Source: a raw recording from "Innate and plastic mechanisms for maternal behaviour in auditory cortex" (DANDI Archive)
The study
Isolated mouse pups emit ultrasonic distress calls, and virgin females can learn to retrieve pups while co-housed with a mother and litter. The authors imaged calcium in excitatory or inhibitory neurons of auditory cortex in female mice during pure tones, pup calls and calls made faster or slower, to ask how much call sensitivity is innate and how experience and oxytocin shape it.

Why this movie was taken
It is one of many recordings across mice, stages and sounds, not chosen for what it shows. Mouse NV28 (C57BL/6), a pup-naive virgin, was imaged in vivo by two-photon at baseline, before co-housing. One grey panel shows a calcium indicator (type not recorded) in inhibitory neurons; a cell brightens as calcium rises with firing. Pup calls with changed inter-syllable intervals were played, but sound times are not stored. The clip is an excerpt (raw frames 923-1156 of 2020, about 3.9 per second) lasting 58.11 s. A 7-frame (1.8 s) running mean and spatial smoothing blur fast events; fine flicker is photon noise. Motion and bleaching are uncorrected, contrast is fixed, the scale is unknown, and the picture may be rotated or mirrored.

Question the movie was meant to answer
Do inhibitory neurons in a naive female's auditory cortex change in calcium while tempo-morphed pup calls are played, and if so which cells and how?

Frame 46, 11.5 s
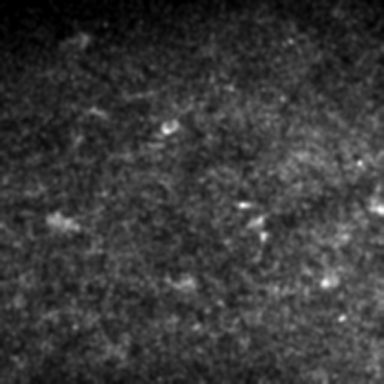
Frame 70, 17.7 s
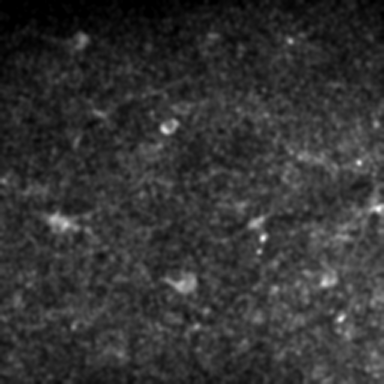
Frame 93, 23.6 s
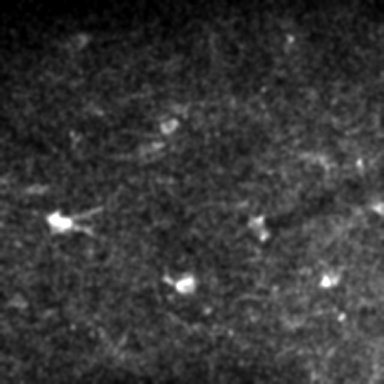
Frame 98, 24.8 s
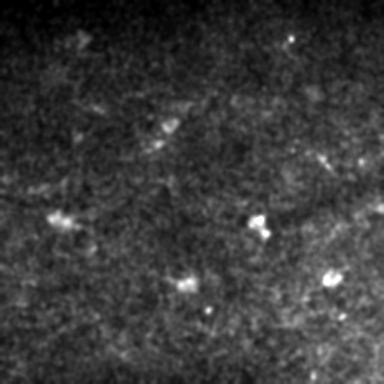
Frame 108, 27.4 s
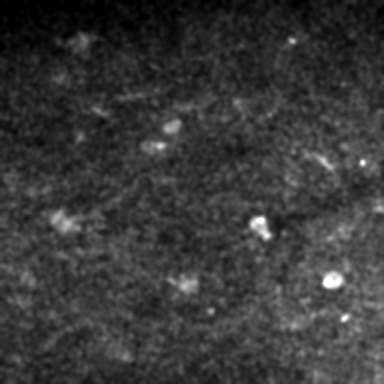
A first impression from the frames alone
Two distant interneurons share a two-step calcium rise with stable outlines. Seen: both somata brighten by about 18.5-20 s, fall back partly near 21.5 s, then climb to their brightest level of the clip at 23-24 s. They keep the same outlines and processes. The triangular and filled somata, which track the imaging depth, are dim for most of this time. Near 18.5 and 22.5 s the surroundings look alike, but the pair is clearly brighter at the second moment. Smaller joint rises occur near 5-6 s and 16.5 s. Established: interneurons of one class often share excitatory or neuromodulatory input. Inference: this is real shared firing in a naive female, driven by sound, arousal or movement. It is the clip's best evidence that calcium changed, but the cause is unknown.

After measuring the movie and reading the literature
Two distant inhibitory neurons brighten together in steps
In the auditory cortex of one female mouse with no pup experience, 2 of 7 measured inhibitory neurons rose and fell together in two steps that shifts in imaging depth do not readily explain, although the cause is unknown and shared activity among inhibitory neurons is already known.

What would settle the cause cannot be done here: there are no sound times, no behaviour record, no z-stack and no cell labels.

What is seen: two of seven measured somata, 140 pixels apart in the auditory cortex of one pup-naive female, brighten together in one two-step event. The multipolar cell goes 232, 422, 318, 498 at 18.2, 20.5, 21.5 and 23.6 s; the lower cell 209, 332, 314, 450. The dip is shallow in the lower cell. Correlation is 0.92, and 0.82 without the event. The 1.8 s running mean inflates slow correlations and hides any lead, but none of 20,000 surrogates with the same spectrum reached 0.92. Averaging cannot place the rise in two cells and not in their neuropil. The 58 s excerpt does limit the finding to one event, and the pair was picked as the best.

The main rival is focus, because a single plane cuts moving tissue. For the first step, 17 frames with similar depth markers never exceed 252 and 250, against 408 and 338; five closer matches agree. For the second, brightest step there is no close match; looser ones (15 and 5 frames) are also far dimmer. Surroundings stay as similar across the rises as elsewhere, and outlines hold while the filled soma changes form. After regressing out the surroundings the pair keeps r = 0.78, whereas focus-linked pairs drop to 0.27-0.36.

Against this: in-sample models explain 62-77% of the pair's variance, brightness correlates with lateral drift (0.48, 0.46), and held-out prediction fails for the ring soma too. The fall at 24.5-26 s coincides with a focal jump, so it is not a calcium decay. I hold about 85% that the joint rises are mainly calcium.

Other movies do not replicate it firmly. Three of five hold distant soma pairs above 0.7, but none of 70 pairs stays above 0.7 after the same regression, which may also remove real shared activity. The same pair could not be followed: the lower soma is out of plane in the later recording.

Sound, arousal and movement are untested; peaks are irregular. The source paper was unreadable. The nearest opened paper reports strong within-type interneuron correlations in awake visual cortex; another finds stronger correlations within inhibitory subclasses. What is left as new is one untyped pair in a naive auditory cortex. This is a plausible, ordinary case of a known kind, not evidence of a pup-call response.

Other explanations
- Depth drift alone (about 10%): needs both cells centred at a depth reached only at 19-24 s. For: no 0.5 SD match at the second step, dx maximum near 23 s, no z-stack. Against: the first step has matched frames and is far brighter, stable outlines, reversal at 21.5 s in near-constant surroundings.
- Calcium plus depth, depth setting the 24-26 s fall and the 40 s minimum: likely, and included in the best explanation.
- Neuropil or laser change (about 1%): neuropil does not rise.
- Coincidence of independent slow signals (about 3%): 0 of 20,000 surrogates, but a selected pair and a short clip.
- Cause, if calcium: arousal or movement (about 45%; no behaviour record; the focal jump after 23 s may mark movement), sound (about 20%; irregular peaks, spaced 3.3-10.8 s and 1.5-11.5 s, largest autocorrelation 0.16), unresolved local or common input (the rest). None is tested.

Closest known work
Nearest: PMC6557841 (passages opened). Awake mouse V1, two-photon: PV within-type correlation mean 0.56, VIP strongly synchronised, one SST subtype strongly coupled, another uncoupled. Same: synchronous interneuron calcium, with some interneurons uncoupled. Differs: visual cortex, typed cells, many pairs. Left as new: only the setting (naive auditory cortex during pup calls) and one untyped pair.
PMC9279161 (passages opened): V1 correlations stronger within than across inhibitory subclasses; subclasses differ in modulation by running and arousal.
PMC7318612 (passages opened): z shifts of a few microns change somata relatively little and boutons strongly; bears on the focus rival.
PMC8387235 (passages opened): virgin auditory cortex and pup calls; nothing on interneuron pairs in the passages seen.
PMC6751373, PMC9683790, PMC5946730 (search openings only): movement, reinforcement or locomotion recruit VIP cells.

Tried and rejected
- A 4 s stimulus rhythm: no autocorrelation support.
- A lead of one cell: r 0.926 and 0.927 at lags 0 and 1 frame.
- Same pair in rec_15980835: field matches after a shift of about 18 px and a multipolar-like soma is near (75,200), but no soma at the lower position.
- The other three raw correlations above 0.7 in the main clip: two checked fall to 0.36 and 0.27 after background regression, so treated as focus.
- My first reading that similar pairs in 3 of 5 movies are replicates: the best raw pairs fall from 0.89, 0.73 and 0.76 to 0.37, 0.27 and 0.34; (141,86) with (296,236) in rec_15981055 keeps 0.63.
- Several high-r pairs in the automatic survey are neuropil spots.

